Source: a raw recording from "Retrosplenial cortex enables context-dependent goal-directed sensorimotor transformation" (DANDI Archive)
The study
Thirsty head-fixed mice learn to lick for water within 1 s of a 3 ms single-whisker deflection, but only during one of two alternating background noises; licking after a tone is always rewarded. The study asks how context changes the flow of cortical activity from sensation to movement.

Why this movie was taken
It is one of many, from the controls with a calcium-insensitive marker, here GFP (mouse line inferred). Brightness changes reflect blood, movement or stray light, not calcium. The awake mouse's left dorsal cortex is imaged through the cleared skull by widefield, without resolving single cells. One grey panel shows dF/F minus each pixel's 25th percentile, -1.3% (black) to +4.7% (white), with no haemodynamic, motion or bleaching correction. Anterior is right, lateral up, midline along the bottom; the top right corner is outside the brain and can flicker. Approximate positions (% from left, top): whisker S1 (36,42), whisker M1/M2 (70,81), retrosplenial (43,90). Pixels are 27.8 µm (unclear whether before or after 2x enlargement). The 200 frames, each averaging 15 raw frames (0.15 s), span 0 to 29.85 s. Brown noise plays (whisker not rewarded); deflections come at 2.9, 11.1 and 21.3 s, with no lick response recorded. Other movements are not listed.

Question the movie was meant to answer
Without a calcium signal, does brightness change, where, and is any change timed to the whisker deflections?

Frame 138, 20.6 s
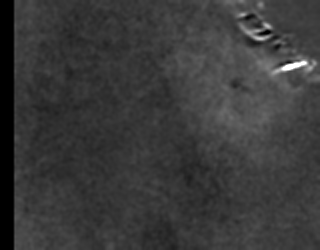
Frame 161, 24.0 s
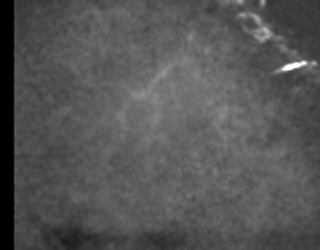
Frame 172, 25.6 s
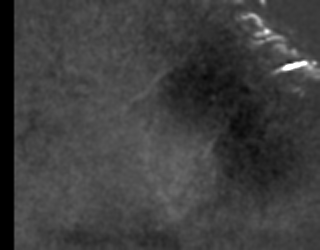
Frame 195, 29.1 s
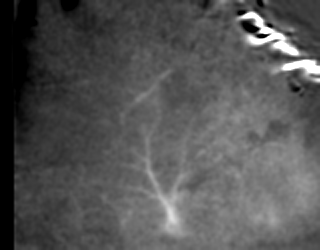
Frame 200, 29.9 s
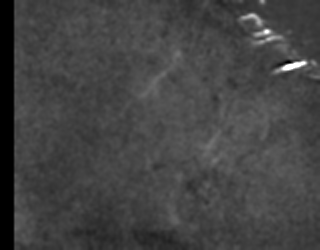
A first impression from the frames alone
A compact, nearly round GFP dip forms and clears in about 1 s without a whisker deflection. Seen: at about 27.5-28.5 s one patch, roughly a fifth of the field wide, falls to the display floor while nearby tissue changes far less; a faint remnant persists at 28.9 s. It overlaps the lateral lobe of the 25.6 s territory and the weaker patch at 19.5 s. Known: local arteriolar dilation adds haemoglobin and dims GFP. Inference: one arteriolar supply territory, or a focally active orofacial or forelimb area, dilates repeatedly; probable movement at 27.3-27.5 s comes just before. In an uncorrected calcium movie this could pass for focal inhibition.

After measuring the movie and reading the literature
Local blood-like dimming near mouth cortex, cause untested
In one recording of a mouse whose cortical glow cannot report nerve activity, an oval patch near the tongue-and-jaw area dimmed for one to two seconds with no whisker touch, most likely because local blood volume rose, although blood was not measured and the trigger is unknown.

Untested first: there was no reflectance channel, face video, arterial map or raw vessel image, so neither blood nor the trigger was measured. What is counted is one clear event, and one partial recurrence, in one movie of one mouse.

In this mouse the cortex glows with GFP, which does not report calcium, so a dark spot cannot be read as neurons falling silent. The spot is real. Between 27.45 and 28.5 s an oval patch, about a fifth of the field wide, darkens from roughly +0.8% to -1.25%, partly clipped, while tissue around it reaches -0.25%. After removing what its surroundings predict it stands 6 SD below the first 24 s; none of 224 sites fell as far in those frames, though one came to -0.93% against -1.14%. The local deficit lasts about 1.8 s, longer than the reader's 1 s, because whole-field brightening hides its end. No whisker deflection had occurred for 6 s, and none of three darkens the site. Averaging, smoothing and baseline subtraction could not make such a change, although the excerpt says nothing about how often it happens.

The patch lies beside the approximate tongue-and-jaw sensory point. A weak partner appears near the anterolateral motor point (about -2.6 SD) but none at the tongue-and-jaw motor point.

In the three other GFP movies the same site darkens beyond its surroundings after seven of eight first licks, and after none of six no-lick events across four movies. That favours blood-like dimming around licking. It does not single out this site: surroundings usually fall too, and other cortex falls more. Compact dark patches also occur at other sites in other GFP movies, and on this evidence a dilating vascular territory is as good an account as orofacial drive.

A local rise in haemoglobin is my explanation, about 75% likely; orofacial drive specifically, about 35%. Haemoglobin is known to produce negative contrast in uncorrected maps. Movement of the brain is less likely: the patch shows no displaced-vessel relief, persists after edge motion stops, and none of 13 earlier motion bouts was followed by a comparable dip. Yet the dip begins about when the edge moves at 27.3 s and bottoms 0.45 s later, too fast for that movement to drive it by usual vascular delays (established knowledge), so an earlier hidden trigger or spontaneous dilation is required.

The passages of the source paper I read do not describe single events of this kind. The nearest paper opened, PMC12119086, already reports behaviour-linked GFP changes from blood. What is left is one focal example at another site: a caution that uncorrected recordings can mimic focal inhibition.

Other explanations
(1) One vascular (arteriolar) territory dilating without special orofacial drive: about 35%, part of the 75% above. For: rounded lobes at 25.6 s, vessel-bounded patches, compact patches at other sites in other GFP movies, core peaks 24.3 and 27.0 s. Against: nothing decisive; no arterial map. (2) Whole-field fluctuation with higher local gain: contributes to the absolute drop but leaves -6.1 SD. (3) Brain displacement or defocus: about 12%. For: starts with edge motion; licking frames in another mouse show motion relief. Against: no relief in the patch, persists at 28.05-29.0 s when edge motion is at baseline, 13 earlier bouts lack it. Raw frames were not available, so displacement was not measured directly. (4) pH or metabolic quenching of GFP in interneurons: about 5%, untested. (5) Window, skull or stray light: about 3%; the footprint is not fixed, and extra light would brighten. (6) Processing: averaging 15 frames (0.15 s) and 0.8 px smoothing cannot create a patch tens of pixels wide lasting 1.8 s; subtracting a per-pixel constant cannot create a time change; a low F0 could scale local amplitude, partly controlled by the ring gain; clipping only flattens the trough. The chosen 30 s excerpt prevents estimating frequency. (7) Whisker deflection: rejected, 0 of 3 darken the site (+0.11, +0.12, -0.03).

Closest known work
Nearest: PMC12119086 (opened): widefield and two-photon GFP responses to locomotion and gratings, about 1%, spatially heterogeneous, attributed to haemodynamic occlusion. Same: calcium-independent GFP change with behaviour. Differs: averages in V1 and ACC; what is left here is one focal, unaligned event near orofacial cortex. PMC8285666 (opened): tdTomato controls in a whisker/lick task, negative intrinsic signal in visual cortex about 1 s after a visual stimulus, positive midline/frontal signals; averages, other sites. PMC4922613 (opened): global plus local haemodynamics in awake mouse visual cortex; reflectance, stimulus-driven. PMC8802326 (opened): review, face/body fidgets drive spontaneous haemodynamics; no such GFP case in the passages read. PMC5003860 (opened): uncorrected GCaMP map dominated by negative haemodynamic contrast after whisker stimulation; same mechanism.

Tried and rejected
My first-draft claim that isolated compact dips are absent from other movies: too strong; a shape detector and frames show compact patches at other sites. It also flagged frames 59-60 of the main movie at (230,120), 8.9 s, which on viewing is a vessel-centred dark spot leading a whole-field fall, and frames 189-200 of the same mouse's other session, which follow a vessel rather than a patch. Template search in the same mouse's other movie: best r 0.63, during broad post-lick dimming. Orofacial pair linked throughout the movie: not established, r 0.37 over frames 1-160, matched by 14% of equally spaced pairs. Lick dimming centred on this site: rejected; minimum at (191,148). Motion-to-residual correlation: best 0.26 at 1.5 s and positive, i.e. movement is not generally followed by local dimming. The 29.1 s bout falls in the recovery and is not counted. Two lick windows are truncated by the clip end. GCaMP movies mix calcium and blood and were uninformative.

